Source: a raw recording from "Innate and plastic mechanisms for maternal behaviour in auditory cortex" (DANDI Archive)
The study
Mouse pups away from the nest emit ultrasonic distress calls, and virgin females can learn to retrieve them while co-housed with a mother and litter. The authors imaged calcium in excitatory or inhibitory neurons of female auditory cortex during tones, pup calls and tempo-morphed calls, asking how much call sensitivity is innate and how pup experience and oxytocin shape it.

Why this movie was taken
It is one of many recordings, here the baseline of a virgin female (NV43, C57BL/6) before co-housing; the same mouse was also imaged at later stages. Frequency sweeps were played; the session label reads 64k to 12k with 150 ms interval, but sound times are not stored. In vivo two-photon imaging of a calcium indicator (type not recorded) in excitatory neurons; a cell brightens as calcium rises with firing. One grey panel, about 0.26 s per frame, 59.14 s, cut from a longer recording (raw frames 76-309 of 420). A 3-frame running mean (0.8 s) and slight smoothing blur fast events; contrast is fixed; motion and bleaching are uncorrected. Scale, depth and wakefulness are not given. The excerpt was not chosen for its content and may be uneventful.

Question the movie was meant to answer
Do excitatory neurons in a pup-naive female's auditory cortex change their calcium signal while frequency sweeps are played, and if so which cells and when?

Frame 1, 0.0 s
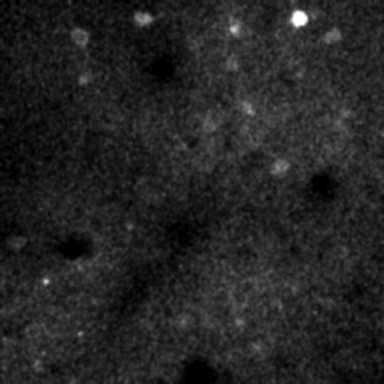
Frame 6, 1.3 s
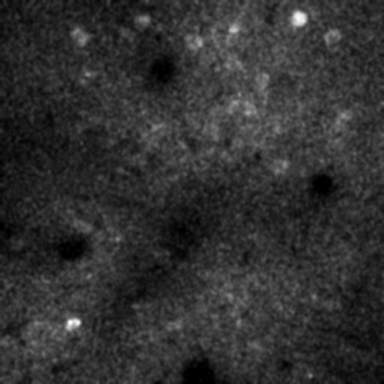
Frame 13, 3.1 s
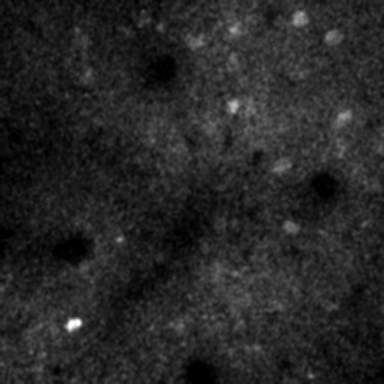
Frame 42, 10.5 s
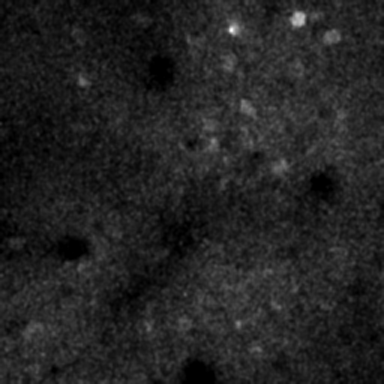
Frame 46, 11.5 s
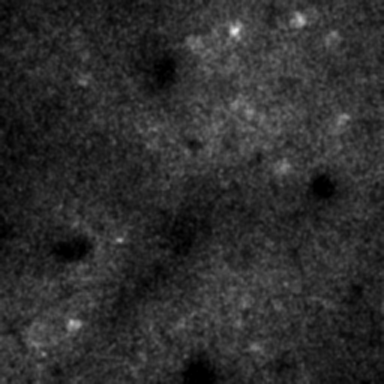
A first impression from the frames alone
A few excitatory neurons lose signal during the shared bouts and are active mainly between them, a possible anti-phase or suppressed class. In the frames the right upper-edge soma falls around the first five haze rises: bright at 0.0 s and dim by 3.1 s, bright at 10.5 s and dim at 11.5-11.8 s, bright at 21.0 s and falling from 21.8 s, at the display's ceiling at 31.5-32 s and much lower by 33.8-34.1 s, then still declining through 42.2 s. It tends to rise again about 3-5 s after a haze onset (near 5, 14, 36.6 and 55.3 s). The left upper-edge soma and the teardrop soma also lose signal after 22.3 s and after 32 s. One end of firing near a bout could be chance, but the repeat suggests that the event driving the neuropil stops these cells. Sound-evoked inhibition that suppresses some excitatory cells is known in auditory cortex. That it resets a slow between-sound activity in particular neurons is inference.

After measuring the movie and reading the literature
One sound-cortex cell pauses after shared brightenings
In a mouse's hearing cortex, one of three named nerve cells showed almost no new activity for about two and a half seconds after each of six regular, probably sound-driven brightenings of the tissue, but many of its "drops" had begun earlier and the other two cells do not reliably do the same.

The test that matters most, alignment to recorded sound times, cannot be run. The tissue brightens together every 10.24 s, six times out of six, so sound playback almost certainly drives it, but this is inferred. There is also no sound-free control.

The first reader saw three bright somata lose signal at these bouts and proposed a suppressed or anti-phase class. The class is not shown: 1 of 3 named cells passes. The left soma and the teardrop fail window-corrected shuffles at every neuropil coefficient (corrected p 0.44-0.98 and 0.12-0.91).

Even in the right upper-edge soma, most drops are mistimed. On unclipped rim pixels, it was already falling at the first frame of the movie and 2 s before bout 2. At bout 4 it brightened into the onset, bout 5 was a tail and bout 6 had nothing to lose. Falls near bouts 2-4 have tau 1.5-2.0 s, like a decay away from any bout (2.2 s), though other between-bout declines are slower.

What survives is a pause in that one cell. It places 0-4% of its inferred drive at 0.25-2.5 s after the rises, where about a quarter is expected. Window-corrected p is 0.029 without neuropil subtraction and below 0.001 with it. All four bout-locked somata place 71-91% there, so the measure detects activity, but small added events can be missed. The cell was firing strongly just before only 2 of 6 rises (perhaps 3), so stopping ongoing activity is barely tested. Its restart at 2.6-3.6 s after all six rises holds only with neuropil subtraction; clear restarts range from 2.8 to 6.7 s. A flat soma also looks suppressed at full subtraction (p 0.03), a warning about this method. The cell's small neighbour behaves alike, but only with subtraction.

Fourteen cells together put 52% of drive at 2.5-5 s, but this is p 0.12 without subtraction and absent at bouts 2 and 3. Late timing therefore competes with suppression.

The other five movies give no replicate: they have 0-4 shared events each, and the same-mouse tone movie yields as many "low" cells (4/24) as this one.

The source paper could not be opened; the record mentions nothing similar. Nearest is PMC7804939, where sweeps suppress ongoing synaptic activity in awake mouse auditory cortex; PMC2214813 shows tone-suppressed neurons. Only the length of about 2.5 s in one bursting cell would be new.

My reading: the pause in one cell is more than chance, about 65%; active inhibition causes it, 25-30%; a suppressed class, about 15%. The mechanism is untested.

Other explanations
1. Chance alignment of slow bursts plus ordinary clearance. For: falls began before bouts 1, 2 and 5, bout 6 had nothing to lose, level test only p about 0.05. Against: R's empty window, corrected p at most 0.029. About 30% for R, 75% for L and the teardrop.
2. Neuropil over-subtraction. For: teardrop and pooled effects vanish at coefficient 0 (pooled early p 0.82 with the late window removed), and a flat soma looks suppressed at coefficient 1. Against: R stays at 4% at coefficient 0. Explains most of the teardrop and pooled effect, about 15% of R.
3. Bursts timed late in the cycle (second sound, rebound, behavioural reaction). For: 52% of pooled drive at 2.5-5 s. Against: bouts 2 and 3 lack it, p 0.12 without subtraction; R's early window stays empty with the late window removed (p at most 0.004). About 30%. Brain motion does not track the bursts, only a weak test of behaviour.
4. Network refractoriness after the bout response: cannot be separated from inhibition here.
5. Motion, focus, clipping: under 5% (shift at most 0.6 px, unclipped rim pixels).

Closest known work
PMC7804939 (opened), nearest: awake mouse A1, slow frequency sweeps trigger long-lasting suppression of spontaneous excitatory and inhibitory currents ("network suppression"), which requires SOM cells. Same: sweeps and interruption of ongoing activity. Differs: whole-cell currents (for tones measured at 50-175 ms), not a pause of about 2.5 s in a bursting cell's calcium. Left as new, if real: only that duration and the possible restart, in one cell.
PMC2214813 (opened): awake rat auditory cortex, single neurons suppressed by tones, others late or offset, mixed locally. Differs: spikes, 100 ms tones, short times.
PMC10372447 (opened): layer 5 imaging; the searched words gave no suppression result.
PMC8387235 (opened): same laboratory; the passages found do not cover this.
PMC12685297 and PMC13725235: seen only as search openings, not opened.

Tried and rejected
Needed tests that could not be run: real stimulus times, all 420 raw frames, a sound-free control, behaviour, inhibitory-cell imaging or silencing. Tests against the reading: drops start before bouts 1 and 2; L and teardrop fail window-corrected shuffles at every coefficient; the 6-of-6 restart at 2.6-3.6 s fails at coefficient 0; pooled early deficit fails at coefficient 0 (p 0.82) and its 14 cells were selected as not haze-locked; other movies not specific. Averaging and excerpting: the 3-frame mean blurs timing by about 0.26 s each way and could shift a burst's end but not create a pause of over 2 s; display clipping hides bright plateaus, so rim pixels were used; the excerpt starts 0.8 s before the first rise, so bout 1 has almost no baseline, and bout 6's cycle is cut at 59.1 s. Neuropil subtraction can create apparent drops in flat or weak cells.

